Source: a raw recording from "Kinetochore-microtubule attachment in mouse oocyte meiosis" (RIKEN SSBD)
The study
The authors ask how the stability of kinetochore-microtubule attachments is regulated in space and time during meiosis I in mouse oocytes, looking at kinases and phosphatases that may act at these sites.

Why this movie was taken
It is one of a set of recordings of oocytes expressing different regulatory subunits of the phosphatase PP2A (B56, B55 or PR72), apparently to compare where they localise. Here the subunit is B56, according to the folder name; the isoform is not stated. No drug treatment is mentioned. Left panel: confocal fluorescence, maximum projection of 17 planes 1.5 µm apart; green is B56 fused to three mEGFPs, magenta is H2B-mCherry (chromosomes). Right panel: transmitted light, middle plane only. Field 30 µm, 0.068 µm per pixel; 66 frames about 15 min apart, 0 to 976 min from the start of filming. The stage at the first frame is not recorded. One frame is missing and black. Whole-field jumps are probably re-centring. Contrast is fixed for this movie alone, so brightness cannot be compared between movies; bleaching is uncorrected, and overlap in the projection need not mean the same depth.

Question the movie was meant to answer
Where is the B56 fusion in the oocyte relative to the chromosomes, and does its distribution change over time?

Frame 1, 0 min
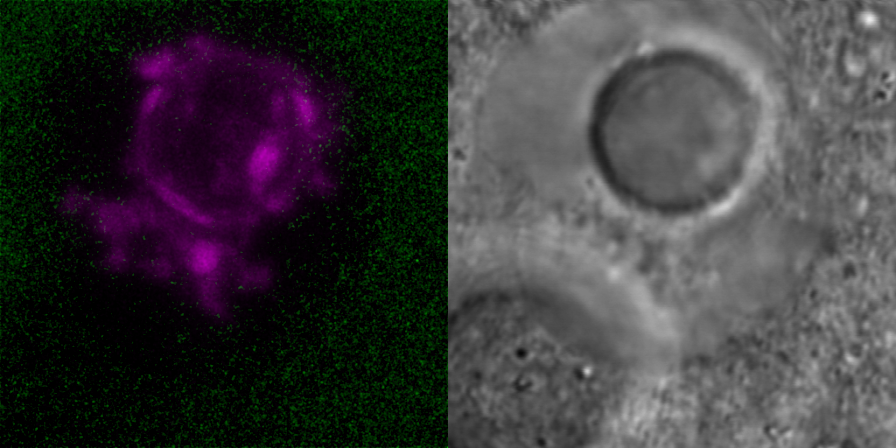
The oocyte is still arrested in prophase I, with its nucleus (the germinal vesicle) intact. Transmitted light shows a smooth nucleoplasm around one large nucleolus, about 11 µm across. H2B-mCherry marks chromatin wrapped around much of the nucleolus, with further strands reaching into the nucleoplasm. The chromatin is therefore not yet condensed into separate bivalents. The brighter clumps are probably clustered pericentromeric heterochromatin. The perinucleolar rim resembles the "surrounded nucleolus" state of fully grown oocytes, which are usually competent to resume meiosis.

On resumption, Cdk1 activity normally breaks down the nuclear envelope, the 20 mouse bivalents condense, and a spindle assembles without centrosomes. Kinetochores then attach to microtubules. In other work, Aurora B/C kinases destabilise these attachments, whereas PP2A-B56, recruited to kinetochores largely through BubR1, opposes that phosphorylation and stabilises them. B56 is the subunit that directs the phosphatase to its targets, so the movie asks where and when it gathers near chromosomes.

For now, B56-3mEGFP is faint and diffuse in the cytoplasm and scarce across the nuclear region, with no foci on chromatin. The envelope probably keeps most of it out, although such weak signal, possibly from early expression, cannot exclude a small nuclear pool.

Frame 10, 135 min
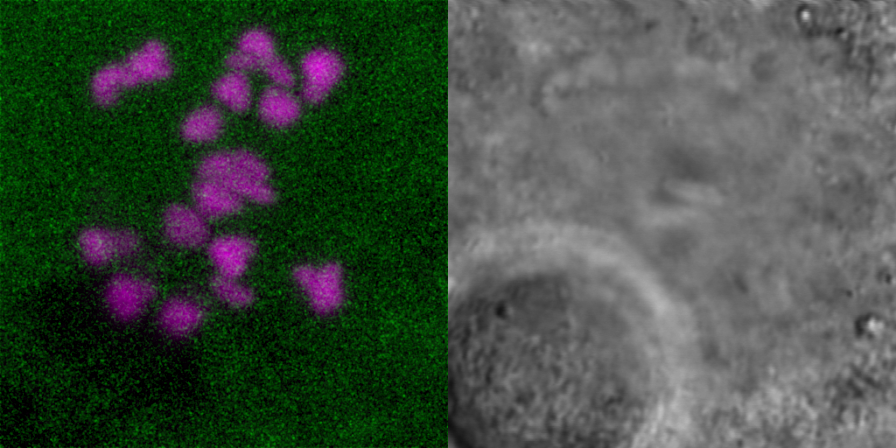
The oocyte has resumed meiosis and entered prometaphase I. By 30 min its smooth nuclear outline and large nucleolus are gone, leaving only a round body about 2 µm across, probably a nucleolar remnant, so the envelope had probably broken down after 15 min, as Cdk1 activity rose. The chromatin collapsed into one compact mass, still clumped at 45 min. By 90 min it had resolved into separate condensed bodies, mostly bivalents, which at 135 min are scattered over about 20 µm with no metaphase plate. Overlap prevents a full count of 20.

Microtubules are unlabelled, but the chromosomes now lie in a smooth, granule-poor zone. In other mouse oocyte work, a growing microtubule mass pushes bivalents outward at this stage, which could explain the dispersal.

B56-3mEGFP enters the former nuclear region at once: almost absent there at 15 min, it matches the surrounding cytoplasm by 30 min, which independently supports loss of the envelope barrier. Overall signal then more than doubles by 135 min, probably through continued translation of injected mRNA. It stays diffuse, with no foci on the chromosomes beyond those expected from noise. A small kinetochore pool could still be hidden, so this does not show that B56 recruitment has not begun.

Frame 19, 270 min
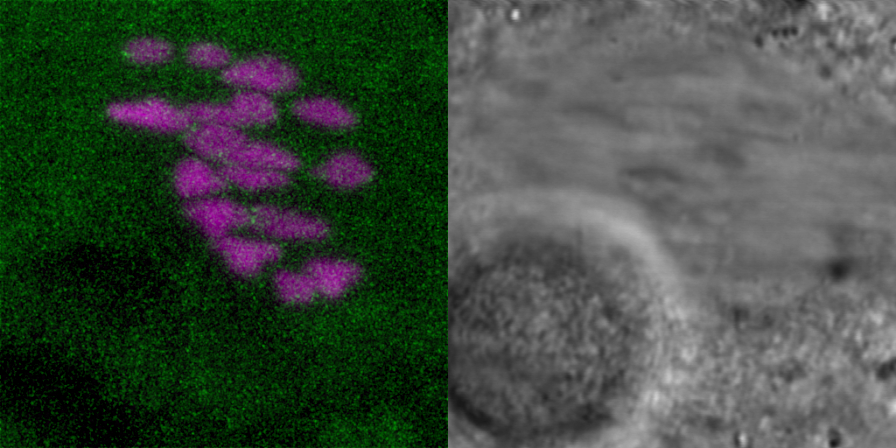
The oocyte has built a bipolar spindle and is still in prometaphase I. The bivalents, rounded at 135 to 150 min, begin stretching near the middle of the group by 180 min. By 225 min most are elongated, several to 4 to 5 µm, with roughly parallel long axes. Fine streaks in transmitted light run the same way, probably marking the spindle axis. Opposing microtubule forces on the homologues, resisted by chiasmata and cohesion, best explain this stretch. The bivalents remain staggered along the axis through 270 min, so congression is incomplete. In other mouse oocyte work, many attachments are still lateral or unstable at this stage.

B56-3mEGFP remains mostly diffuse. Faint specks touch a few bivalent ends at 270 min, where kinetochores would lie, but they barely exceed the noise and do not establish recruitment. B56 is scarce around the large round body beside the spindle, possibly an injection oil droplet, so that gap probably reflects excluded volume rather than regulated localisation.

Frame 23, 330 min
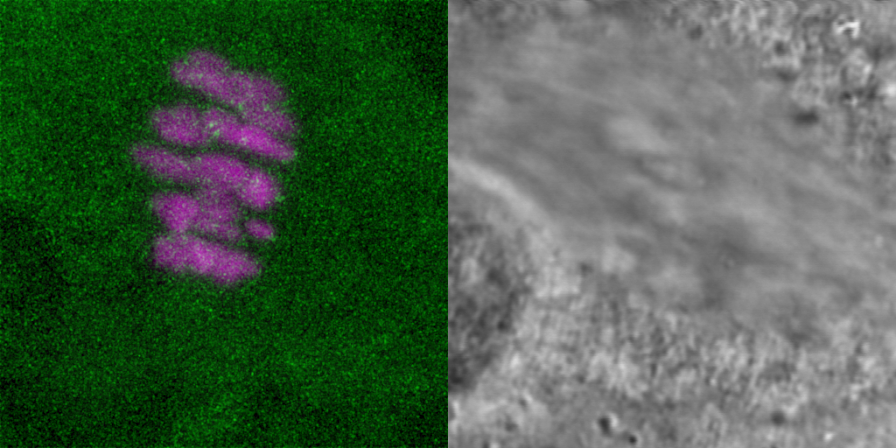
The oocyte is congressing its bivalents toward the spindle equator and is now in late prometaphase I. Their spread along the spindle axis narrows from about 19 to 10 µm, all after 300 min. Congression is not one-way: at 300 min one elongated bivalent lies about 10 µm poleward of the group's centre, but by 315 min the outliers on both sides have rejoined it. Such excursions fit kinetochores still correcting or exchanging attachments, although motor forces on stable attachments could also cause them. Most bivalents stay stretched along the axis and staggered, so this is a loose band, not a tight metaphase plate. Bivalents and spindle streaks tilt together, so the spindle has probably turned as a unit.

B56-3mEGFP stays mainly cytoplasmic, with no clear spindle enrichment. Its dip at 300 min affects the whole field and reverses, so it is not B56 loss. A small chromosome-associated pool now emerges: about six specks at 315 min and eight at 330 min stand clear of the noise at bivalent ends and edges, where the same area of cytoplasm would give fewer than one. Their timing and place fit kinetochores gradually gathering PP2A-B56 as attachments mature, but without a kinetochore marker, and with most bivalents unmarked, the site is only probable.

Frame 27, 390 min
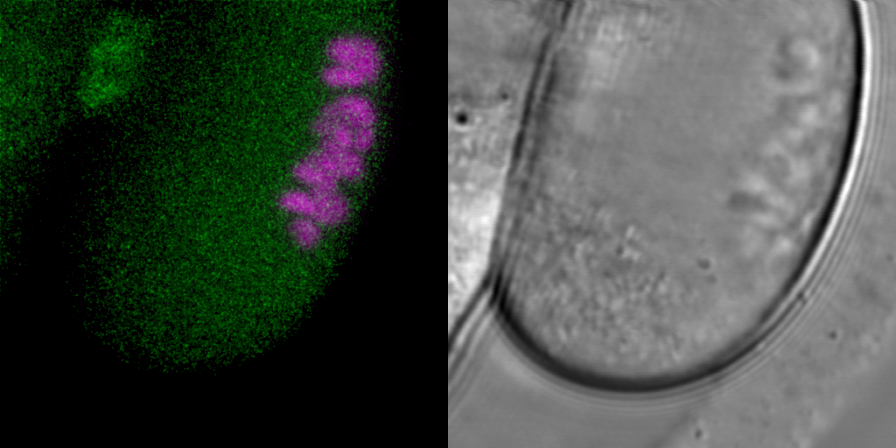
The oocyte has separated its homologous chromosomes and is extruding the first polar body. At 345 min stretched bivalents are still staggered, and at 360 min they crowd into an uneven band. By 375 min two chromosome sets lie about 19 µm apart, so anaphase I began between these frames, without a flat metaphase plate being recorded. APC/C activation and separase cleavage of arm cohesin probably released the homologues.

At 390 min one set lines the outer cortex of a lobe about 24 µm wide, divided from the oocyte by a new membrane boundary. This is almost certainly the polar body; the oocyte's own set is outside the field.

B56-3mEGFP now forms its first large accumulation, a chromatin-free patch at this boundary, probably the spindle midzone constricted by the furrow. In somatic cells, a KIF4A-PP2A-B56 complex works at the anaphase central spindle (PMC7108865); whether that applies here is untested. On the chromosomes, the small B56 specks thin out: about four stand clear of noise at 345 and 360 min, a few remain at 375 min, and none on the polar body set at 390 min. B56 therefore probably leaves the chromosomes around anaphase as the midzone pool forms, although rapid movement or focus could also hide weak foci.

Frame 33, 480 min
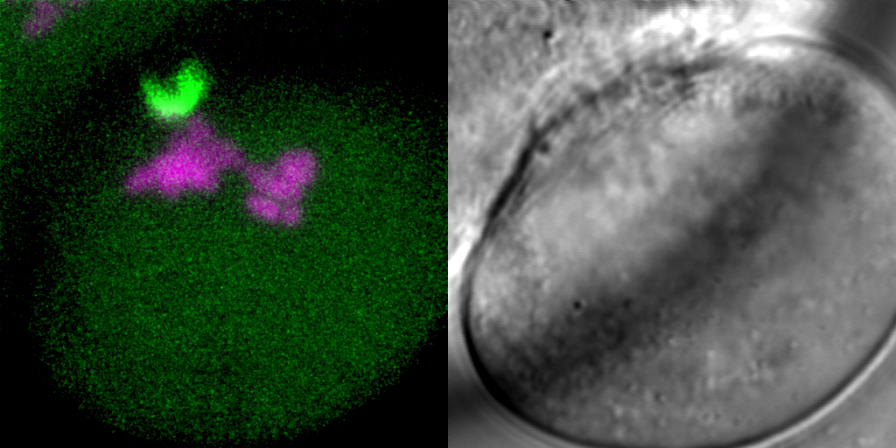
The oocyte is completing polar body extrusion, and its spindle midzone has compacted into what is almost certainly a midbody. B56-3mEGFP was a faint patch about 6 µm long at 390 min and is now an intense cup about 4 µm across, lying between the polar body chromatin and a chromatin fragment just visible on the oocyte side. This supports the earlier midzone reading. Packing of midzone microtubules alone could concentrate the signal, but such strong brightening suggests further B56 recruitment; the patch was mostly out of view from 420 to 450 min.

The polar body's chromosomes, distinct at 405 to 420 min, leave the outer cortex and clump into two blurred masses nearer the midbody. A thin chromatin strand points inward from 435 min and reaches the B56 patch by 465 min. It may be a trailing or stretched chromosome, or a bridge, drawn along residual microtubules; no continuous link to the oocyte is visible. The chromosomes still carry no clear B56 foci.

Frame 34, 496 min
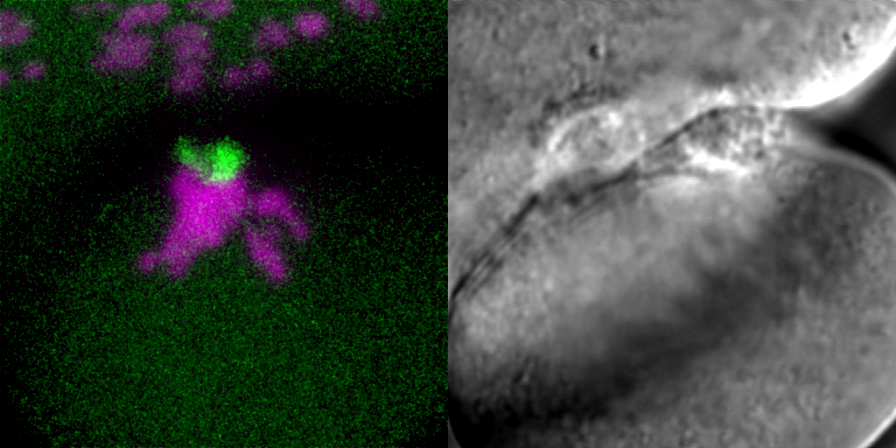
The oocyte has kept its chromosomes condensed after anaphase I, as expected for entry into meiosis II without an interphase nucleus. Re-centring brings its set into view: roughly ten separate H2B-mCherry bodies, probably mostly dyads, spread over at least 25 µm beyond the midbody. This scatter suggests that no metaphase II plate has formed yet. In other work, partial Cdk1 reactivation keeps the chromatin condensed while the second spindle assembles.

In the polar body, most chromatin packs into one mass pressed against the midbody, with a few rod-like chromosomes alongside. About 3 µm without visible H2B separates the midbody from the nearest oocyte chromosomes, which weakens the earlier bridge idea, though a thin DNA thread could escape detection.

B56-3mEGFP stays at the midbody, where the cup now appears as two unequal lobes. Its dimming comes with a fall of about a quarter in polar body cytoplasm, so it need not mean B56 loss; the lobes are most simply a tilted ring seen differently after the field shift. The oocyte's chromosomes carry no clear B56 foci.

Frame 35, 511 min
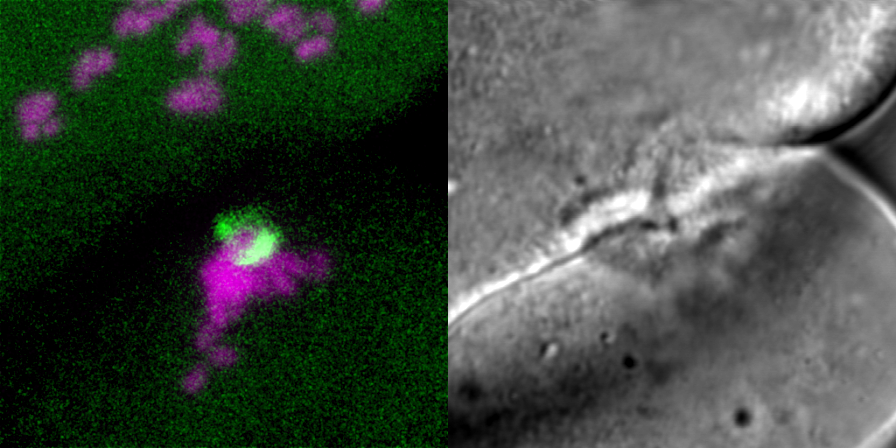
The oocyte and polar body are still joined at, or only just separating from, a persistent midbody, where B56-3mEGFP now outlines a tilted ring about 4 to 5 µm across, brightest on the polar body side, with a dimmer centre. This favours the earlier idea that the two lobes at 496 min were a ring seen at another angle. In other mouse oocyte work, the meiotic midbody has a ring and a cap that bulges toward the polar body (PMC10654508); B56 may be marking one of these. H2B-mCherry overlaps the ring and its centre, but projection cannot show whether chromatin enters it.

The two cells' B56 pools begin to diverge. Cytoplasmic B56 was about equal in both at 496 min, but by 511 min it has fallen by about a third in the polar body while rising by about a quarter in the oocyte. Polar body chromatin is no dimmer, so depth alone is a poor explanation; exchange through the bridge has probably slowed.

The oocyte's chromosomes remain condensed and scattered, with no metaphase II plate and no clear B56 foci. Their nearest member now lies about 7 µm from the ring, up from 3 µm, with no visible H2B between. This further weakens the bridge idea, although rotation could contribute to the wider gap.

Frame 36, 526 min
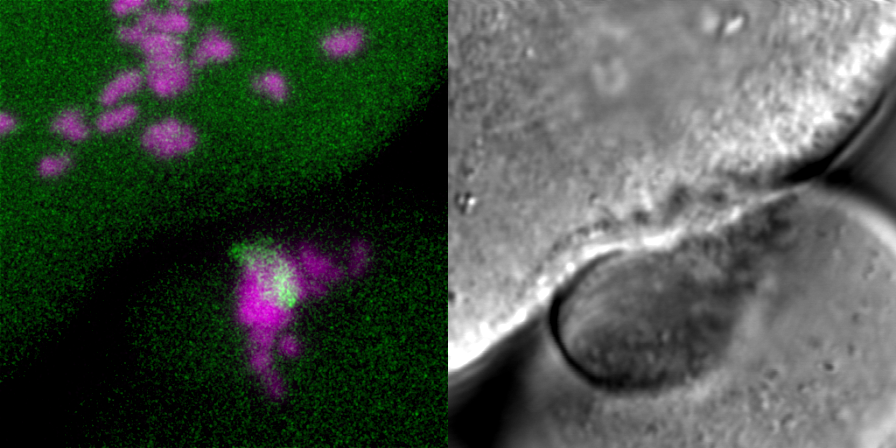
The oocyte and polar body are behaving as separate compartments while a midbody structure persists between them. Cytoplasmic B56-3mEGFP keeps rising in the oocyte but stays low in the polar body, now less than half the oocyte's on the display scale, after being about equal at 496 min. Such a split fits a sealed or nearly sealed bridge, with the oocyte still translating the injected mRNA and the polar body no longer sharing it. Protein loss in the polar body is possible too; depth alone is less likely, because polar body chromatin has barely dimmed.

The bright B56 ring of 511 min now appears as an uneven patch holding about two thirds of its signal, its arc hard to see. A turn of the ring toward the edge-on view or some real loss could explain this. The patch lies on the polar body side, overlapping its main chromatin mass in projection, and a signal-poor gap separates it from the oocyte cytoplasm, so the midbody remnant may be staying with the polar body. Neither channel resolves a final thin bridge, so complete abscission is unproven.

The oocyte's condensed chromosomes remain spread over at least 24 µm; some crowd together, but no metaphase II plate or clear B56 foci are visible.

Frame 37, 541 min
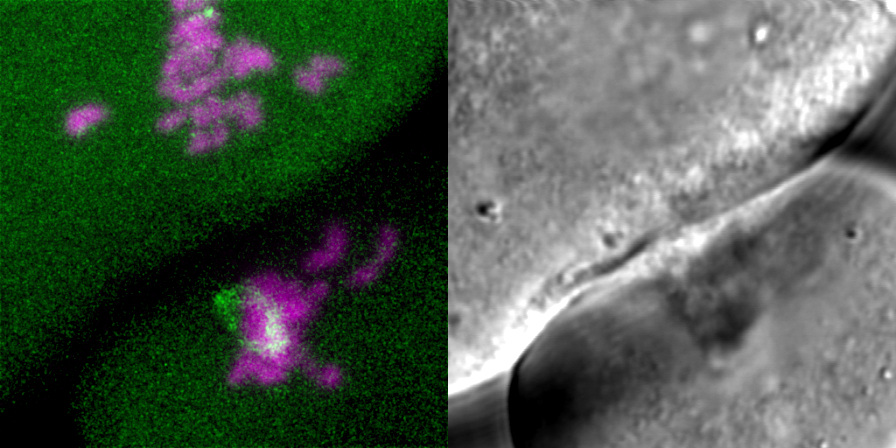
The oocyte is gathering its condensed chromosomes, probably as the meiosis II spindle assembles. Most now crowd into a group about 8 to 9 µm wide that runs out of the field, flanked by two outliers, and the visible spread has narrowed from about 24 to about 19 µm. The group is too loose and irregular to call a metaphase II plate, and re-centring or rotation may exaggerate the change.

B56-3mEGFP begins to build up on the oocyte's chromosomes: signal over them, including both outliers, is now about 10 to 15% above the neighbouring cytoplasm, where it had been nearly level until about 511 min. One small bright focus also stands out at the group's edge. The rise could mark B56 binding at centromeres, where shugoshin recruits PP2A-B56 in other work, but it is still weak.

The polar body keeps its B56 structure, with about as much signal as at 526 min: a curved band over the chromatin and a chromatin-free patch beside it, together resembling the earlier ring. It remains on the polar body side of the gap, and two rod-like chromosomes again lie apart from the main mass. Abscission remains unproven.

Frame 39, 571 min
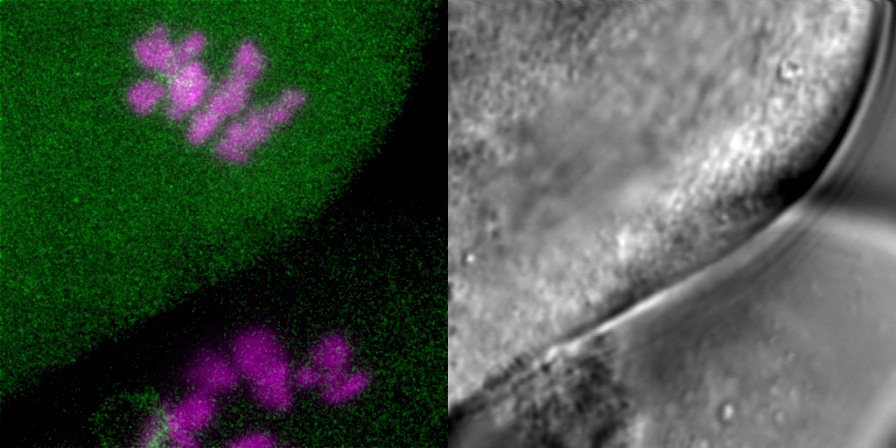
The oocyte is congressing its chromosomes in prometaphase of meiosis II. The two outliers are no longer seen apart by 556 min, though that group still ran out of the field. By 571 min the visible set forms a staggered band about 11 to 12 µm long, with several elongated bodies lying parallel. Some reach 7 to 8 µm, so they are probably overlapping or end-to-end dyads. If their shared axis marks the spindle, it lies roughly parallel to the nearby cortex, as in other mouse meiosis II oocytes. No microtubule label confirms this, and the set is too staggered to call a metaphase II plate.

B56-3mEGFP over the oocyte's chromosomes has risen a little further, to about 15 to 20% above the adjacent cytoplasm. At 571 min the polar body's chromosomes, also labelled with H2B-mCherry, show no such excess, which argues against leakage between channels. No paired, kinetochore-like foci are visible.

In the polar body, B56 outlines an open ring at least 5 by 6 µm at 556 min, showing that the structure persists. Its dimmer 571 min arc may reflect loss or depth, as part is out of view. Cytoplasmic B56 there is now well below half the oocyte's. The polar body chromatin has loosened into separate clumps, with no link to the oocyte visible.

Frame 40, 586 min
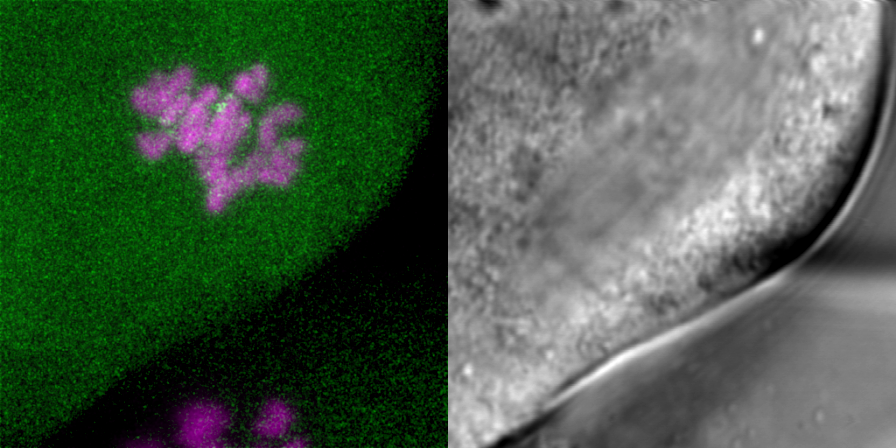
The oocyte is still in prometaphase of meiosis II: its dyads have been rearranged without settling into a plate. The parallel, staggered band of 571 min has become an irregular cluster about 12 by 10 µm, in which fewer bodies share an axis and a branched group projects toward the polar body side. Kinetochores are probably still exchanging attachments, although spindle rotation could also change the projected pattern. In transmitted light, the cluster lies in a smooth, granule-poor zone elongated along the nearby cortex and carrying faint streaks. This supports a spindle lying roughly parallel to the cortex.

B56-3mEGFP stays about 15% brighter over the chromosomes than beside them, and at least four specks now stand well clear of cytoplasmic noise at or near chromosome edges, the clearest in a gap between dyads. Diffuse overlap with H2B-mCherry cannot explain these, so B56 is probably enriched locally on or beside the dyads. Kinetochores or centromeres are likely sites, but the specks are sparse and unpaired. The polar body's B56 structure is out of view, so its fate cannot be followed here.

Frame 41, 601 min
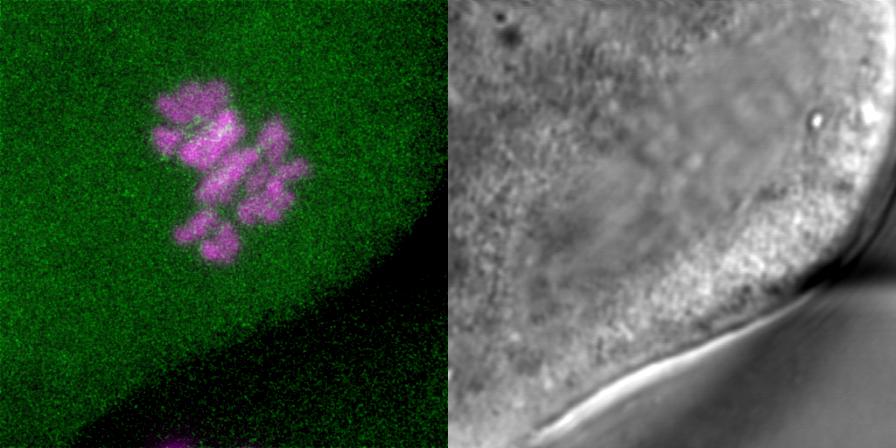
The oocyte is still in prometaphase of meiosis II, but its dyads are becoming better oriented on the spindle. The branched cluster of 586 min has opened into more distinct bodies, and several near the centre, about 4 to 5 µm long, again lie parallel to one another and roughly parallel to the nearby cortex. This is the presumed spindle axis, and the smooth, granule-poor zone persists around it. Kinetochores capturing microtubules from opposite poles could produce this order, although rotation could also reveal it. Orientation has not brought congression: the set still spans about 10 to 11 µm along that axis, much as before, and a small group sits apart toward one side.

B56-3mEGFP again marks the dyads, now as short streaks in the upper group and a few weaker specks. Signal over the chromosomes is about 15% above the cytoplasm beside them and rises with H2B-mCherry density, so cytoplasm showing between chromosomes cannot account for it. A chromosome-associated pool, perhaps at kinetochores or centromeres, is now the best reading. However, there are no paired foci.

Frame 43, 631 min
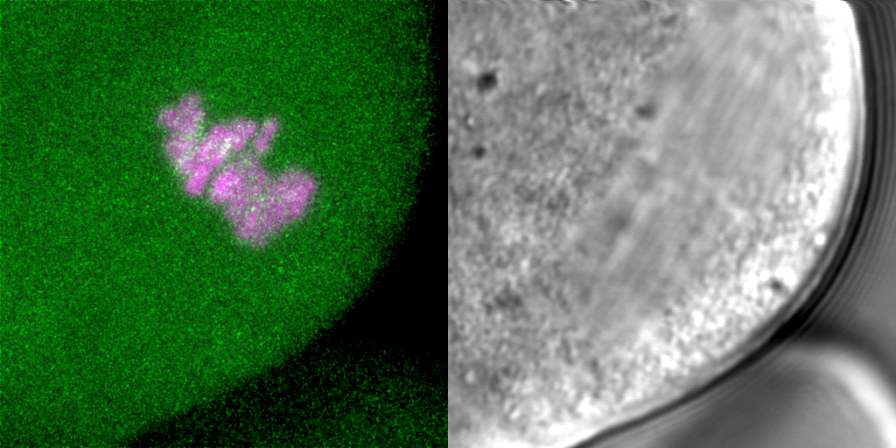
The oocyte has congressed most of its dyads into a loose metaphase II-like band. At 616 min small groups still lay to either side of the central dyads along the presumed spindle axis. By 631 min both have joined the band, and the spread along that axis has narrowed from about 10 to 8 µm. The band, about 12 µm long, now runs across the axis rather than along it. Many dyads still lie lengthwise to the spindle, and one small rod sits off its edge, so the plate is not yet tight. Bi-orientation, with sister kinetochores pulled toward opposite poles, best explains this. Parallel streaks, clearer in the granule-poor zone and aligned with the dyads, support that axis and a spindle roughly parallel to the cortex facing the polar body.

B56-3mEGFP is gathering further on the dyads: signal over them is now 20 to 25% above the cytoplasm beside them, up from about 15% at 601 min, with several specks within the band. Because the comparison is with cytoplasm in the same frame, general accumulation of the fusion does not explain it. In other work, PP2A-B56 protects centromeric cohesin and supports attachment, so centromeres are a likely destination, but without paired foci or a kinetochore marker the site remains unproven.

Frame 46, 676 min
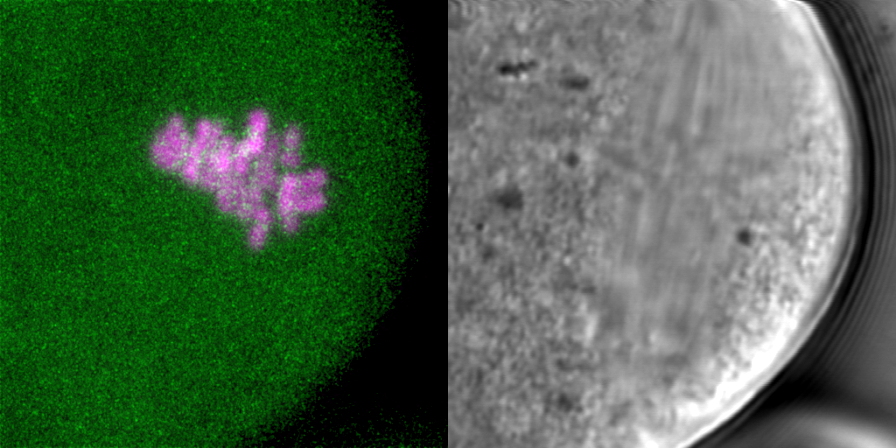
The oocyte is holding its dyads in a loose metaphase II-like band while individual dyads keep moving, so bi-orientation is advanced but alignment is still being adjusted. By 661 min they form the tidiest row yet, a band about 12 to 13 µm long of mostly parallel rods lying lengthwise to the spindle. By 676 min the order has partly loosened: one dyad projects poleward on one side and two or three on the other. Kinetochores oscillating or exchanging microtubules could cause this, as could rotation in projection. No separation into two chromatid sets is visible, which fits the Emi2-dependent metaphase II arrest known from other work, though arrest is not yet demonstrated.

Spindle streaks and dyads have tilted together and the spindle remains roughly parallel to the nearby cortex, so the spindle, or the whole oocyte, has probably turned as a unit.

B56-3mEGFP continues to build up on the dyads. Signal over them is about 30% above the adjacent cytoplasm at both 661 and 676 min, with brighter specks and streaks inside the band rather than a uniform haze. The specks shift between frames but the overall enrichment does not, so it is not a chance overlap; which part of the chromosome carries it is still unresolved.

